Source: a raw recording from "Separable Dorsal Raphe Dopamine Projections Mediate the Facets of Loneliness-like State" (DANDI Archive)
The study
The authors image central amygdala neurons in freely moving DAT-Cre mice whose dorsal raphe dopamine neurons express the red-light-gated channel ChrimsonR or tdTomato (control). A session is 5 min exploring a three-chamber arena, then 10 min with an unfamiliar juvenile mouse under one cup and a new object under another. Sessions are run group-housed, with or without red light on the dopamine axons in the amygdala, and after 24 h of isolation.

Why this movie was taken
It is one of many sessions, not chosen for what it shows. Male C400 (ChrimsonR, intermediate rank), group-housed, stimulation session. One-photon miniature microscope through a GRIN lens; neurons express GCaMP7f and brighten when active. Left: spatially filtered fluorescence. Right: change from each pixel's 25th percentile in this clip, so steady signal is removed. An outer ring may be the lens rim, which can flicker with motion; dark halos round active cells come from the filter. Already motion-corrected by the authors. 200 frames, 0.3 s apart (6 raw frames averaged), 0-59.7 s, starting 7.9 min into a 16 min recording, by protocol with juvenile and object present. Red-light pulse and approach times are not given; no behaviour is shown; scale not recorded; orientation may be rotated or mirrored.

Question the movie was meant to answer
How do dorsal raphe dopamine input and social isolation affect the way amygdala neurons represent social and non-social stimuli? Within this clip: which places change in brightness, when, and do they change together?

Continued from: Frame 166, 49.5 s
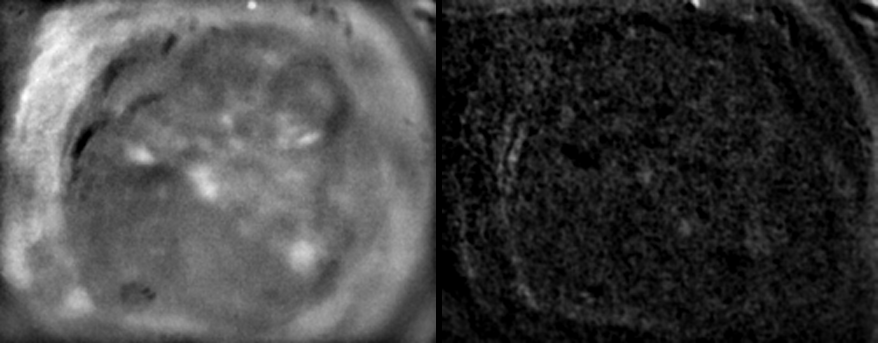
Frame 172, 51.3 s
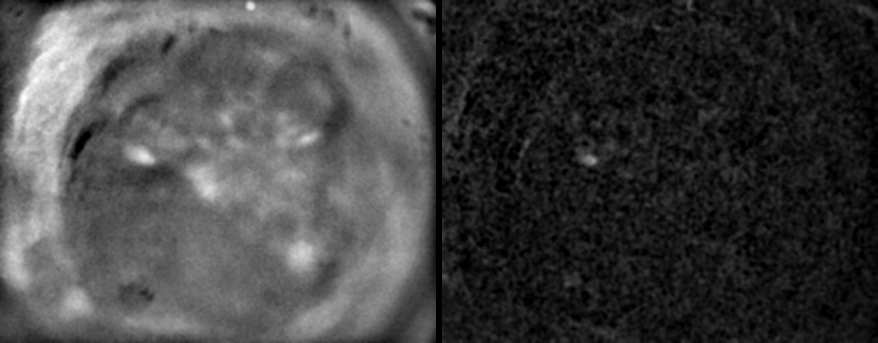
The left elongated neuron ends its pause and begins to fire again while its neighbours stay quiet. The dark patch over its body deepens through 50.4 s and shrinks at 50.7 s, and the cell is already faintly above baseline at 51.0 s. A compact bright spot stands in the same place at 51.3 s, so calcium probably began to recover with a few spikes before a denser run. The rim shows only faint arcs, making image shift an unlikely cause. This quick reversal fits clearance after reduced firing, with or without inhibition; release from inhibition could also have helped restart the cell.

The right pair sits slightly below baseline around 50.1-50.4 s and does not join, again suggesting private drive. The spot between the central and low right bodies fades over about a second, as calcium from a few spikes would. A faint site beside the low dark feature persists from 50.7 s, perhaps one weakly active cell.

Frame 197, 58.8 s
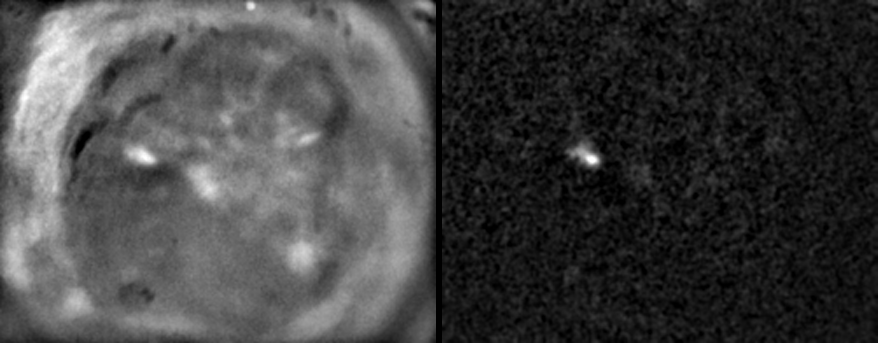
The left elongated neuron completes one strong firing episode, falls back, then bursts again, still without the right pair. Its faint signal at 51.3 s peaks near 53.1 s and is still bright at 53.7 s, so it probably kept firing. The small neighbour above it, active near 11 and 21 s, joins and peaks at 53.4 s. By 55.2 s mainly the compact end glows, and at 56.4 s the far-left part is below baseline. At 57.3 s that far-left part rises first, while the compact end stays low until a burst starts at 58.5 s and is bright at 58.8 s with the rim quiet. The upper neighbour does not join this time. Different onsets again suggest separate cells whose partnership varies.

Near the low dark feature, the faint site brightens distinctly at 52.2-52.5 s, fades by 53.7 s and returns weakly at 54.6 s, probably brief transients in one cell. The streak and upper-rim patch return at 52.5 s while the field has shifted little, yet stay dark with the rim arcs at 55.2 and 57.6 s. Movement therefore explains them poorly, and they probably mark fine processes or out-of-focus cells.

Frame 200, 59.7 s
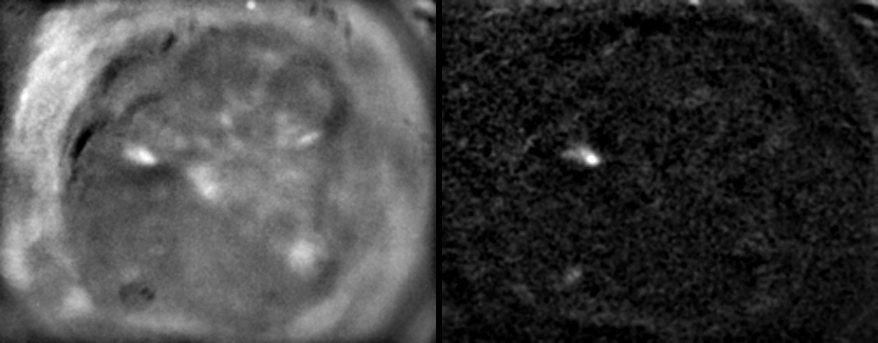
The left elongated neuron sustains its burst to the end of the clip, probably through continued spiking, because its compact end stays bright for about a second when clearance alone should have dimmed it. The signal is strongest there and extends to the far-left part, which also brightens. A proximal process would look like this, but that part fired without the compact end at 35 s, so a second cell joining is more likely.

The site beside the low dark feature joins it. A trace is already visible at 58.8 s with the rim quiet, and it strengthens by 59.1-59.7 s. Rim arcs from 59.1 s may exaggerate the rise, but the early start favours weak firing. This site also brightened at 52.2-52.5 s during the left neuron's previous episode, so the two may sometimes share an input; it has also fired while the left neuron was silent. Faint patches near the centre and above the left neuron do not last.

Over the minute, recruitment shifted from regional events including the right pair toward firing dominated by the left neuron and the cells beside it. Changing input, arousal or dopamine modulation could explain that, but the clip cannot separate them.

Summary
Central amygdala neurons, mostly inhibitory, turn sensory and state signals into output. Spikes load them with calcium, which GCaMP7f reports as brightening that fades once firing slows. Here activity was sparse and intermittent. A mid-field neuron flashed at 4.5 s, the left elongated neuron peaked at 6.9 s, and the lower right neuron erupted at 7.5 s. A regional group including the central site and the right partner joined at 9.6-9.9 s, then decayed at different rates. Firing became staggered: left at 12-13 s, the lower right neuron at 15.3-15.6 s, left again at 18 s, the right partner at 18.6-18.9 s. A second regional event peaked near 21 s. The right pair then faded and fired no further strong burst. The left neuron fired at 26-28 s; at 34-36 s two cells flanking it were active while it was silent; at 41.1 s the mid-field neuron led a small group. After mostly quiet seconds, with weak cells at 46-48 s, the left neuron, below baseline since about 46 s, fired at 51-54 s and 58-59.7 s. Most low-field tissue stayed silent.

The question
This movie answers the within-clip question partly. Brightness changes chiefly at the left neuron and three small cells around it, the right pair, the central site and a separate mid-field neuron. Sites rise together at 9.9 and about 21 s, with a streak and an upper-rim patch that also behave like calcium signal, and partly at 41.1 s, when left and mid-field rise without the central site. Often they fire separately. Coupling is therefore loose and its membership varies. Movement of similar or larger size at 2.7, 24.9 and 33.9 s brings no such bursts, so it cannot explain them, though it clouds faint sites. The wider question is not answered: there are no pulse or approach times or behaviour, and one clip cannot be compared with control or isolation sessions.

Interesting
First, the adjacent right neurons twice fired in the same order, lower then partner (7.5 then 9.9 s; 15.3 then 18.6 s), with overlapping signals. Staggered inputs or release from local inhibition could do this; in slices one such neuron can halt another's firing, sometimes followed by rebound (PMC5364643). The order is clear, but twice is few, the first partner rise belonged to a regional event, and the mechanism is a guess. Cross-correlation over the session, then paired recordings in slices, would test it.

Second, the left neuron burst repeatedly while the right pair went quiet after 25 s. Slow modulation or changing input might shift which cells dominate, or this may be chance. I am confident of the pattern in this minute only. Aligning whole sessions to light pulses and approaches, against tdTomato controls, would test it.

Third, the two cells flanking the left neuron rose together at 34-36 s and again at 39.6-40.2 s, while the neuron between them was at or below baseline. They may share an input that excludes it, or help suppress it, though the filter's halo could deepen the dip; confidence is moderate that they are separate cells and low on the cause. Source extraction on the unfiltered recording, with motion regression and shuffled event times, would test it.

